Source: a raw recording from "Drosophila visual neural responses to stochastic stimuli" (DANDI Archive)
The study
The authors alter ion channel expression in single neuron types of the fly motion-detection circuit and ask how the timing of excitatory and inhibitory inputs affects the speed tuning of motion detection. Direction-selective T4 cells (light edges) receive excitation from Mi1 and Tm3 and inhibition from Mi4 and CT1.

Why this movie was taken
It is one of many recordings from control and manipulated flies, collected to measure the responses of individual cell types to visual stimuli; it was not chosen for what it shows. A living female fly with RNAi against the calcium channel cacophony in Mi1 was imaged by two-photon microscopy (930 nm) in the optic lobe. Tm3 neurons express GCaMP6f (grey, brighter when calcium rises). One panel, fixed contrast. The clip covers 0 to 59.69 s in 195 frames, about 0.31 s apart, each averaging 4 raw frames (3621-4400 of 11577), so faster changes are blurred; times assume 13 Hz (a header says 3 Hz, taken as an error). Frames appear already motion-corrected, with 1 px smoothing; no bleaching correction was added. The stimulus during this clip is not stored; stripes or uniform flicker are probably stray light. Scale and layer are not recorded; no structures are labelled.

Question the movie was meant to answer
Does Tm3 fluorescence change during the clip and, if so, where, when, and locally or across the field?

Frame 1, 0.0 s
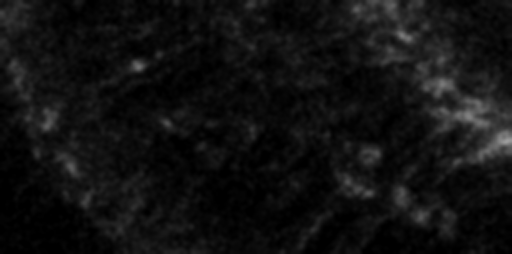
Tm3 neurons are columnar cells of the fly's optic lobe. From other work, their dendrites in the outer medulla receive input from the lamina neuron L1, they depolarise when light increases, and their axons carry that ON signal to the inner medulla, where they excite T4 dendrites, and on to the lobula. Mi1 carries a parallel ON signal to T4. Here RNAi targets the calcium channel cacophony in Mi1, which should weaken Mi1's transmitter release. Tm3 is not targeted, so its GCaMP6f reports whether this partner pathway still carries calcium signals, or is altered indirectly through the circuit.

At this moment the Tm3 arbors sit at a low, uneven signal. The strongest GCaMP6f fluorescence lies in a branched band of neurite along one side of the neuropil, with smaller clumps nearby that are probably terminals or dendritic tufts. A row of fainter clumps lines the opposite edge, and thin processes and isolated spots, perhaps axons and varicosities, cross the dim region between. The two bands may be different synaptic layers, but that is a guess. One frame cannot separate high calcium from dense neurites or strong expression, so this pattern serves as a reference, not proof of rest, for judging later changes.

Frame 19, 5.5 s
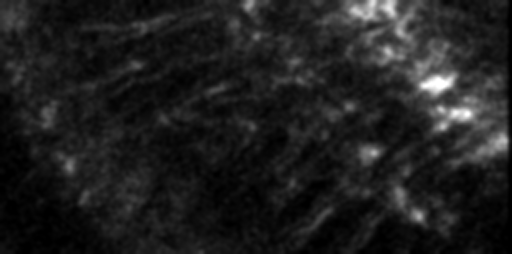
Calcium probably rises in Tm3 arbors along the strong band, but unevenly and in steps. One clump there brightens by about half by 0.9 s, as thin neurites, probably axons, stand out across the dim region. It falls back by 2.5 s, climbs again with its neighbour to about twice its starting level by 3.1 s, and dips by 4.9 s. Adjacent columns sharing ON drive or ongoing circuit activity would produce such shared reversals, though the stimulus is unknown. GCaMP6f decays within about a second, so separate bouts of calcium entry could follow one another this quickly.

Until 4.9 s the opposite edge does the reverse: its clumps lose a quarter to a third of their signal and the isolated varicosity about half, so the band's early gain is not a uniform gain or light change. The change from varicosity to axons may also mean a small shift in depth. The last step differs. Between 5.2 and 5.5 s the band, the axons and the opposite edge all brighten together, by about 30-75%. A drive shared by all Tm3 arbors could do this, but so could a change in excitation or collection, so the rise does not establish a visual response or an effect of the Mi1 knockdown.

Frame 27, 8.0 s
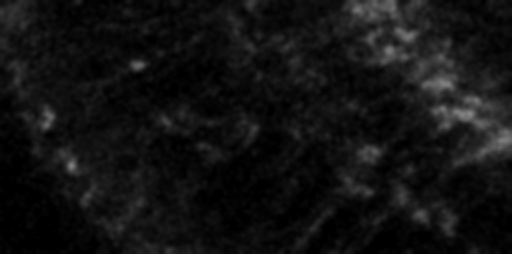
Calcium in the Tm3 arbors of the strong band probably peaks at 6.2 s and then falls, most convincingly in the second half of the fall. From 5.5 s the two main clumps gain at least a quarter more, limited by saturation, and the clump beside the band over half. The opposite edge and varicosity rise with them. By 7.1 s everything has dropped: the main clumps by about 40%, the opposite edge and varicosity by about a quarter. Over the same second the thin neurites, probably axons, fade and short curved processes stand out, so a small depth shift or a change in which neurites are active accompanies this first part.

From 7.1 to 8.0 s the view is settled. The main clumps lose another third with their outlines kept, and the bundle at the band's end follows after 7.7 s, while the opposite edge and varicosity stay level. Focus explains that selective loss less well, because the structures in view no longer change. Reduced calcium entry in the band's columns, with extrusion and GCaMP6f unbinding setting the decline, would fit, perhaps because they lose drive from L1; the stimulus is unknown.

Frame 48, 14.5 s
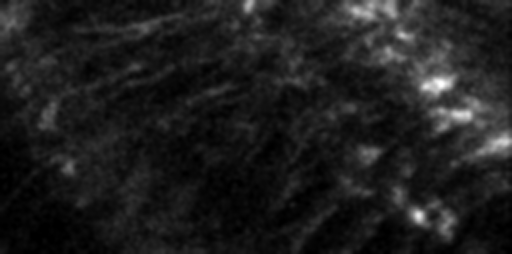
The Tm3 arbors dim across the field and then brighten steeply across the field, so these large swings are not events in particular columns. To 10.2 s the band sinks a little further while the opposite edge holds. By 11.4 s every region has lost about a quarter to a half, with the opposite edge halved. A dark margin at 11.1-12.3 s shows that the tissue also moved sideways, so focus may contribute; a loss of drive to all Tm3 neurons is possible but not shown.

The view then changes: from 11.7 s thin neurites, probably axons, emerge and the isolated varicosity becomes less distinct. The recovery comes in steps, the sharpest at 12.6 s. By 14.5 s the main clumps and the rest of the band reach about three times their low and the opposite edge more than twice. The varicosity gains only half, which suits a shift in the processes sampled or a change in which neurites are active. Common drive to Tm3 would raise band and opposite edge together, but so would returning focus. Similar neurites accompanied the band's gain before 5.5 s, so the two views may each recur.

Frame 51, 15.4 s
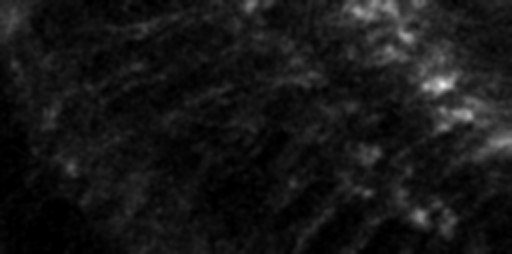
The Tm3 arbors lose signal across the whole field in nearly the same proportion, so this dip is a shared change rather than a loss of drive to particular columns. Between 14.5 and 15.1 s the main band clumps, the bundle at the band's far end, the clumps beside the band, the varicosity and the opposite edge all fall by about 30-45%. The brightest clump looks softer at the low. By 15.4 s all but the varicosity and one opposite-edge clump have begun to recover, without one part of the band leading clearly.

The thin neurites, probably axons, dim along with everything else, but the same set of processes stays in view. A move to a different plane should favour some structures over others, so it explains this dip poorly. What remains is a brief change in excitation or collection, a momentary blur, or a fall in calcium shared by all the Tm3 neurites, which GCaMP6f could report over this second if the drive were field-wide. These cannot be separated here. Unlike the later part of the 7-8 s decline, which spared the opposite edge, this dip gives no support for column-specific signalling.

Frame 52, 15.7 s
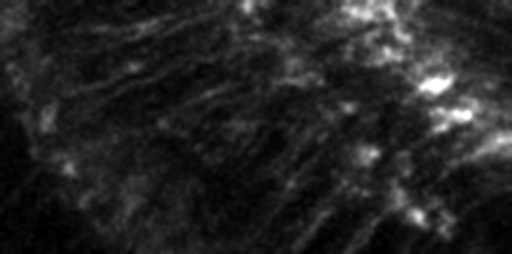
The Tm3 arbors regain signal across the whole field within one 0.31 s step, and the rise is again almost proportional everywhere. The main band clumps, the far bundle, the clump beside the band, the varicosity and the opposite edge all gain roughly 60-95%. The main clumps look the largest winners only because they start brightest, and their cores now saturate. Thin neurites, probably axons, become clear continuous lines between the two edges, but the same lines were already present during the dip, so the view has not changed to another depth.

The rebound therefore reverses whatever caused the 15.1 s low. GCaMP6f can rise this quickly, and ON drive through L1 arriving in all columns at once would brighten every Tm3 neurite together. A recovery of excitation or collection would look the same, and without a calcium-independent reference they cannot be told apart. Nothing here singles out particular columns or reveals anything specific about the Mi1 knockdown.

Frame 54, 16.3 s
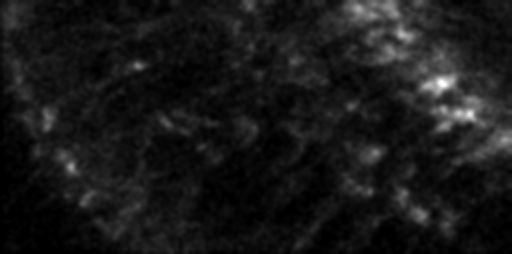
The Tm3 arbors of the strong band lose signal again, with a switch in which neurites are visible and possibly a fall in calcium in the band. By 16.0 s the thin neurites, probably axons, are fading and the clump beside the band is dimmer, while the two main clumps stay near-saturated. By 16.3 s those two have lost about a quarter and the clump beside the band more than a third, keeping their positions and rough outlines. That delay could mean calcium entry stopped later in these columns, but saturation could also hide an earlier decline.

The opposite edge and varicosity barely share the loss, falling by about 15% or less from 15.7 s, and short curved processes appear between the edges. A small depth shift would favour one set of processes over another, as would a change in which Tm3 arbors are active; loss of light everywhere is unlikely. The same order, axons fading as the band peaks and then falls, occurred near 6-7 s. The repetition about 10 s later makes random drift less likely and leaves room for a timed event, such as a stimulus change, that alters calcium, brain position or both.

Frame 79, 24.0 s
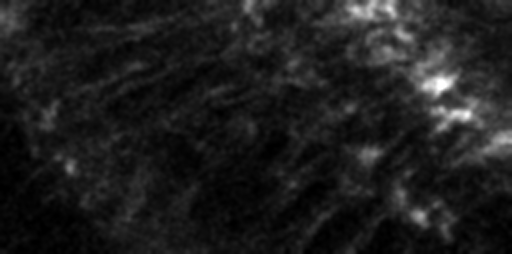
Calcium probably falls in the strong band's Tm3 arbors at first, and the band later brightens again with a renewed change of view. From 16.3 to 17.5 s the two main clumps lose 40-45% while the opposite edge and varicosity lose less than 20% and the same structures stay in view. That selective fall suits GCaMP6f decay after calcium entry slows in the band's columns. Short rises at 18.8 and 19.7 s reach the opposite edge as well, so they are shared changes.

From 20.3 to 21.8 s the opposite edge and varicosity lose about 40%, thin neurites, probably axons, reappear, and the main clumps change little. The axons return about 10 s after they emerged near 11.7 s, so the change of view is recurring on a regular beat rather than drifting at random. A small repeated brain movement or alternating activity in different Tm3 arbors could cause it.

The main clumps then gain about 70% by 24.0 s, with one jumping first at 22.2 s, and the opposite edge about half. The lag would fit calcium rising at different times in adjacent columns, but the neighbour also starts then, so it is weak evidence. Regular timing would suit a repeated stimulus, without proving one.

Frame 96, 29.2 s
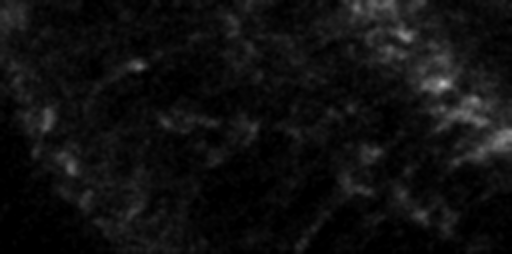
The Tm3 arbors of the strong band reach their brightest at 25.5 s and then lose signal, with falling calcium plausible in the first part of the decline. The axons fade and opposite-edge clumps and the varicosity sharpen between 25.5 and 26.5 s, about 10 s after the same switch near 16 s. From 25.8 to 27.4 s the main clumps fall by nearly 40% and the rest of the band by up to half, while the opposite edge and varicosity lose less than 20%. After 26.8 s the view is stable and the band continues down, so changing depth cannot easily explain all of it.

The 28.3 s rebound is different. Band, opposite edge and varicosity all rise together by about 20%, the far bundle more, and fall together by 29.2 s, mostly by a quarter to a third. The short curved processes remain visible throughout, so this swing is not an exchange of depths. It is either activity shared by many Tm3 arbors or a change in excitation or collection. One main clump looks different as it fades, but the signal is then weak. The decline is stepwise, slower than GCaMP6f decay alone, and no stimulus is recorded to tie it to a visual response.

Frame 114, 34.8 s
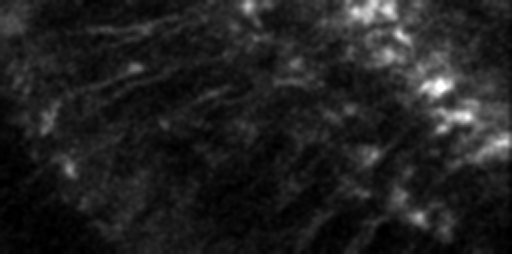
The Tm3 arbors stay dim and then recover in two field-wide steps. To 30.8 s little changes. By 32.0 s the opposite-edge clumps lose up to 40% or more and the varicosity nearly 40%, the short curved processes between the edges fade and faint thin neurites, probably axons, appear, while the main band clumps hardly change. The axons thus return about 10 s after their last appearance, which again favours a repeating event over slow drift.

Between 32.0 and 32.3 s signal jumps by 50-100% in the band, the far bundle, the varicosity and the opposite edge alike. Calcium entering all the Tm3 arbors at once could rise this fast with GCaMP6f; a recovery of focus or excitation is the alternative. The signal sags to 33.8 s and climbs again by 34.8 s, by 40-80% in every region, with clump outlines and axons kept. Since opposite edge and band gain in similar proportion, this second rise also looks shared rather than confined to a few columns. Common drive through L1 is a candidate, but a visual response remains unproven.

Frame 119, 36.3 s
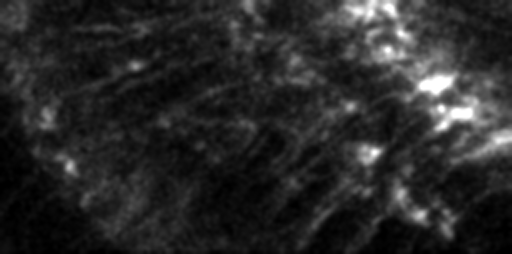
The Tm3 arbors dim and then brighten to near saturation. One early step is a fair candidate for calcium entry in individual columns; the rest of the rise is field-wide. By 35.4 s the band, the axons and the opposite edge have all faded by about 15-30%, so no particular columns lose drive.

At 35.7 s one main clump brightens by more than a third with its outline kept, against about a fifth in its neighbour and the opposite edge and little in the far bundle and the clump beside the band. At 36.0 s the neighbour and the clump beside the band rise steeply, and both climb further by 36.3 s. A lag of about 0.3 s could reflect ON drive reaching adjacent columns at different times, or a tilted plane passing through them in turn.

The later gain is not confined to the band. From 35.4 to 36.3 s the opposite edge rises by about 60% and the main clumps by at least 70-100%, limited by saturation, while the clump beside the band more than doubles. Fine processes sharpen between the edges as everything brightens. This brightest moment comes about 10 s after the last, which suits a repeated event, but a visual response remains unproven.

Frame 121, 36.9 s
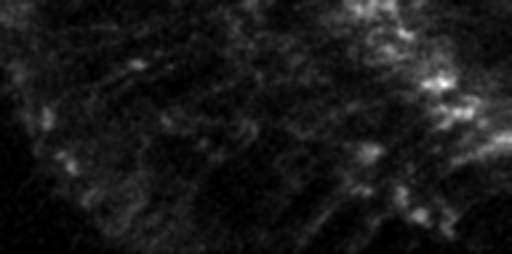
The Tm3 arbors lose signal within 0.6 s, as a field-wide drop combined with another switch in which neurites are seen. Falling calcium may add to the loss in the band. By 36.9 s the main clumps are down by about 40% and the clump beside the band by nearly half, but the opposite edge has also lost about a third and the varicosity a fifth. The thin neurites, probably axons, disappear, so the opposite-edge clumps and varicosity stand out again against a darker field although they too are dimmer. A short curved process persists between the edges.

This is the fourth such switch, each about 10 s after the one before and each just after the band's brightest moment. Such regularity favours a timed event, moving the brain slightly or changing which Tm3 arbors are active, over random drift. The main clumps keep their outlines and resolve into smaller spots as they leave saturation, perhaps separate Tm3 terminals. The speed suits GCaMP6f decay after a brief calcium rise, but the shared part of the drop means that this step alone does not show column-specific calcium.

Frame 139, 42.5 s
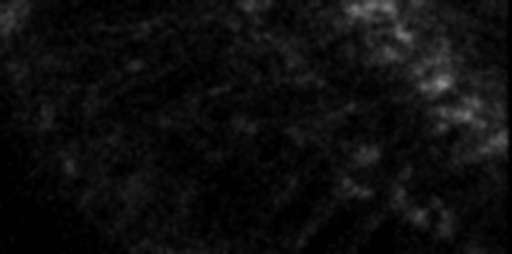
Calcium probably keeps falling in the Tm3 arbors of the strong band, and the field later dims with another change of view. From 36.9 to 37.8 s the main clumps lose a further quarter, and by 40.6 s they are well below that, while the varicosity stays level and the opposite edge loses less than about 20%. The same short processes remain between the edges, so the selective loss is hard to assign to depth. Lower calcium in the band's columns is the simpler reading, and a general loss of drive to Tm3 would not spare the rest.

At 41.5 s one main clump brightens slightly while its neighbour does not, which is too small to count as a calcium event. By then the varicosity is fading and long thin neurites, probably axons, are appearing, again about 10 s after the last time. By 42.5 s the opposite edge and varicosity have lost 60%, against 10-40% in the band, and a dark margin shows sideways movement. The steep loss at the opposite edge resembles the lows near 11.4 and 32.0 s. Movement accompanies it, but a drop of drive in those arbors is not excluded.

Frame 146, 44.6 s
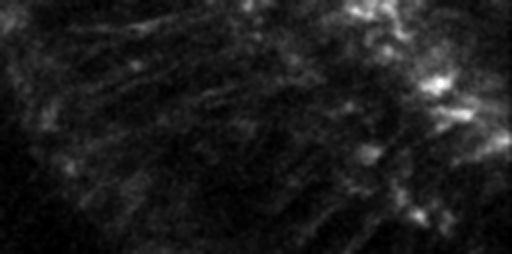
The Tm3 arbors regain signal across the whole field in two stages, both shared by band and opposite edge. Between 42.5 and 43.1 s the main band clumps, the clumps beside the band, the varicosity and the opposite edge all brighten by 50-100%, and thin neurites, probably axons, resolve into lines. Sideways movement ended over the same time, so refocusing may explain part of this, while calcium entry into Tm3 neurites everywhere would also raise them together.

The gain stalls at 43.4 s, when all regions slip back. From 44.0 to 44.6 s the main clumps climb by a little over a quarter, nearly in step and with positions kept, and the opposite edge and varicosity gain just as much in proportion. This second stage is therefore not confined to the band's columns. Common drive through L1 could produce it, as could better focus or excitation. The neighbour has condensed from a diffuse patch into a narrow streak and one axon sharpens again at 44.6 s, so focus may have changed a little. No separable visual response emerges.

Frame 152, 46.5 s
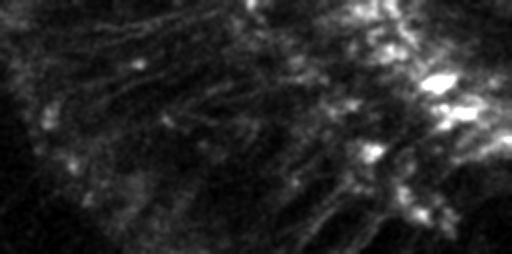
The Tm3 arbors sag and then brighten to near saturation, and both changes run through the whole field. From 44.6 to 45.5 s the main clumps, the clump beside the band, the varicosity and the opposite edge all fade by about 20-30%, so no particular columns lose drive.

The recovery begins across the field at 45.8 s, followed by large steps at 46.2 and 46.5 s. Between 45.8 and 46.5 s the opposite edge gains about 50%, the varicosity about 90% and the clump beside the band more than doubles. Both main clumps rise nearly in step with positions and broad outlines kept, but saturation hides how far. ON drive or circuit activity reaching many Tm3 arbors together would produce such a rise. Fine branches resolve beside the main clumps and a new small spot appears between the edges, so focus may contribute, although brighter neurites also show more detail.

The isolated varicosity stands out while the axons are still visible, so two fixed views do not describe every moment. This brightest phase again follows the last by about 10 s. That suits a repeated drive to Tm3, but proves no visual response.

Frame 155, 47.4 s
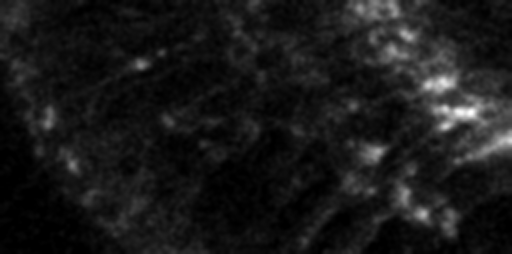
The Tm3 arbors of the strong band lose signal over about 0.9 s. Falling calcium in the main columns could contribute, but the set of visible neurites is changing too, perhaps through a small depth shift. The axon-like processes fade first, by 46.8 s, while both main clumps are still near saturation and the varicosity briefly gains. A small spot and a thin process then appear beside the varicosity.

The main clumps shrink from saturation by 47.1 s and drop most steeply by 47.4 s, holding position and resolving into the same smaller spots. One falls by nearly 40% and its neighbour by about 30%, and the clump beside the band by almost half. The opposite edge loses about a quarter and the varicosity little more than a tenth, so part of the decline is shared and part is specific to the band. Preserved outlines and this speed fit GCaMP6f decay after calcium entry slows, perhaps unequally between columns, though saturation hides when each decline began. The early loss of axons repeats the order of the previous declines about 10 s apart, so a timed event may change calcium and view together.

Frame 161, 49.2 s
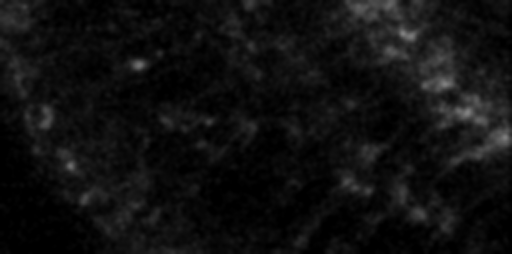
Calcium probably falls in several Tm3 columns of the strong band, because signal keeps dropping there while the view hardly changes. The decline is staggered: the clump between the band and the dim region fades first, by 47.7 s, and loses its compact shape. The brighter main clump stays high through 48.0 s and then drops steadily to 48.9 s. The oblique bundle and the lower chain of clumps largely hold until 48.3 s before dimming.

By 49.2 s the two main clumps have lost half or more, while the varicosity has lost about a sixth and the opposite edge about a quarter, mostly in the last frame. The main clumps keep their positions and broad layout, and a fall over one to two seconds suits GCaMP6f decay after calcium entry slows. The persistence elsewhere rules out bleaching or lost light across the field as the main cause. The short curved processes between the edges stay in place too, so a change of depth explains little of this fall, although one opposite-edge clump looks ring-like at 49.2 s. Staggered timing would fit columns losing drive at different moments. With the stimulus unknown, the fall cannot be tied to a visual response.

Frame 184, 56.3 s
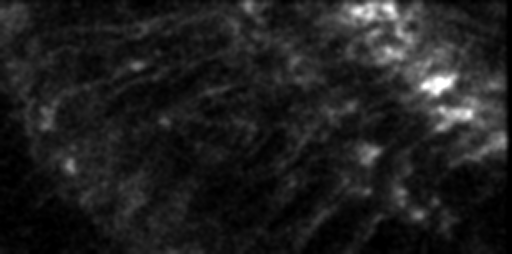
The Tm3 arbors of the strong band stay low, then brighten to near saturation, first with the whole field and finally with a gain largely limited to the band. At 51.7 s one main clump brightens slightly while its neighbour hardly changes, too little to count as a calcium event, and a dark margin shows sideways motion. By 52.3 s the opposite edge and varicosity have lost 25-35% of their 51.4 s level. Thin neurites, probably axons, begin to appear at 52.6 s, about 10 s after their last return, and nearly every region stays dim to 53.5 s. This repeats the order seen at 41.5-42.5 s.

Axons resolve from 53.8 s. At 55.1 s band, varicosity and opposite edge all jump by about 30-55% within 0.3 s, a shared step like that at 32.3 s. From then to 56.3 s the main clumps and one end of the band gain about 20-40%, while the opposite edge gains less than 15% and the oblique bundle nothing, and the same axons stay in view. Calcium rising across several columns fits that late gain better than a depth change, but finer detail in the band also sharpens, so focus may contribute, and no visual response is established.

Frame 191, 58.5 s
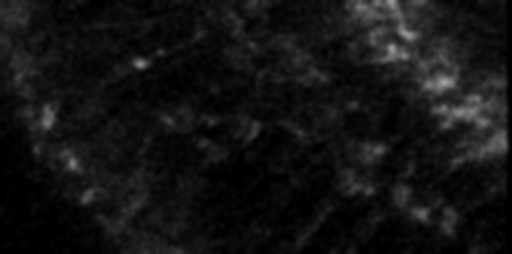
The Tm3 arbors of the strong band hold near saturation until 56.9 s and then lose most of their signal, with falling calcium the better explanation for the later part. The view changes first: by 56.9 s the long thin neurites, probably axons, have faded on the varicosity's side and short processes appear between the edges, while the main clumps are still near their brightest. The clump beside the band and a pair of axon-like processes near it also peak then. This switch comes about 10 s after the one near 46.8 s.

All of these drop together by 57.2 s, with a small loss at the opposite edge. From 57.2 s the view is settled. By 58.5 s the main clumps lose a further 40%, and the clump beside the band nearly half, keeping their positions and broad outlines, while the varicosity and opposite edge lose less than 15%. A fast fall followed by a slower tail resembles GCaMP6f decay after calcium entry slows. Lost light or drive everywhere is ruled out, and movement is not a sufficient explanation once the same neurites stay in view. The unknown stimulus still prevents calling this a visual response.

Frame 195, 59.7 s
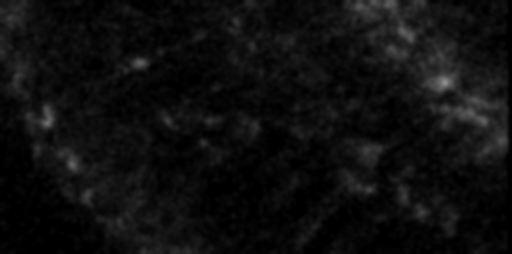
The strong band's Tm3 arbors continue sinking, mostly within the first 0.3 s and then slowly, which suits the tail of GCaMP6f decay after calcium entry slows. By 58.8 s several band clumps, the bundle at the band's end and the smaller clumps beside the band have dimmed, and they stay low. By 59.7 s the band has lost a quarter to 40% since 58.5 s, against 15-20% at the varicosity and opposite edge, so Tm3 has not lost all drive. One band clump holds up better and looks like a compact spot, while its neighbour looks like a narrow streak. The same neurites remain in view, so these outlines may only be the parts that stay brightest at low signal; a slight depth shift is possible but not needed.

Over the clip, Tm3 fluorescence changes repeatedly, partly across the field and partly in the band alone, on a cycle of about 10 s. The falls in the band that follow each switch of view, while the opposite edge largely holds, are the best evidence for local calcium change. Without a stimulus record, a calcium-independent reference or a matched control, neither a visual response nor an effect of the Mi1 knockdown can be established.

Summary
Tm3 neurons carry ON signals from the medulla to T4, in parallel with Mi1. Here Mi1 expresses RNAi against cacophony, while Tm3 expresses GCaMP6f. Tm3 fluorescence rises and falls on a cycle of about 10 s, most strongly in one band of arbors that probably contains branches of several columns. The band is brightest near 6.2, 16.0, 25.5, 36.3, 46.5 and 56.6 s. For about half of each cycle thin neurites, probably axons, are prominent; for the other half an isolated varicosity, short curved processes and sharper opposite-edge clumps replace them. Each peak falls at the switch from the first view to the second.

Three kinds of change overlap. Some are field-wide and nearly proportional everywhere, such as the 15.1 s dip, the 15.7 s rebound and the 32.3 s jump. Some accompany the switches, where dark margins and changed outlines point to small movements, as near 11.4, 42.5 and 52.6 s. After each switch the band falls with little change in view, most clearly near 7-8, 16.3-17.5, 37-38, 47-49 and 57-58.5 s, while the opposite edge loses much less. Calcium probably drives much of that selective fall. The final view resembles the first, so progressive bleaching does not explain the changes.

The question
The movie answers this partly. Tm3 fluorescence clearly changes, both locally and across the field. The local part is clearest from 16.3 to 17.5 s, when the main band clumps lose 40-45% against under 20% at the opposite edge. The field-wide part is clearest from 15.4 to 15.7 s, when every region gains 60-95% with the same structures in view. That could be drive shared by all Tm3 arbors or a change in excitation or collection, and a move to another depth explains it poorly. Without stimulus timing or a calcium-independent reference, a visual response is not proven. A control fly's recording exists, but its imaged region and contrast differ, so no knockdown effect can be read from the comparison.

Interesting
First, the rhythm is regular: fluorescence and view both repeat at about 10.2 s if the 13 Hz rate is right. Fluorescence in two other knockdown flies and one with slowpoke RNAi in Tm3 repeats at nearly the same interval, and a control fly does so more weakly. A shared, timed visual stimulus is therefore more likely than a rhythm arising in this fly alone, and the Mi1 knockdown is not needed for it. I am confident of the recurrence and moderately confident of the stimulus. Aligning the full recordings to stimulus logs would test it.

Second, the switch between views may be a small brain movement, a change in which Tm3 arbors are active, or both. Most structures keep their positions, yet one opposite-edge clump changes shape and the field shifts sideways at some switches. In one other knockdown fly and one overexpressing slowpoke, a limited group of arbors brightens and dims on a similar cycle without this exchange of structures, so local activity can follow it. A calcium-insensitive marker in Tm3 with volumetric imaging would separate the two.

Third, adjacent band clumps sometimes change out of step (35.7-36.0 and 47.4-48.3 s). Neighbouring columns may gain or lose drive at different times, but single Tm3 cells also collect input from several columns (PMC5435463), and a tilted plane could mimic a lag. Confidence in a neural lag is low. Faster, unsaturated imaging of single labelled Tm3 cells during localised flashes would distinguish these.

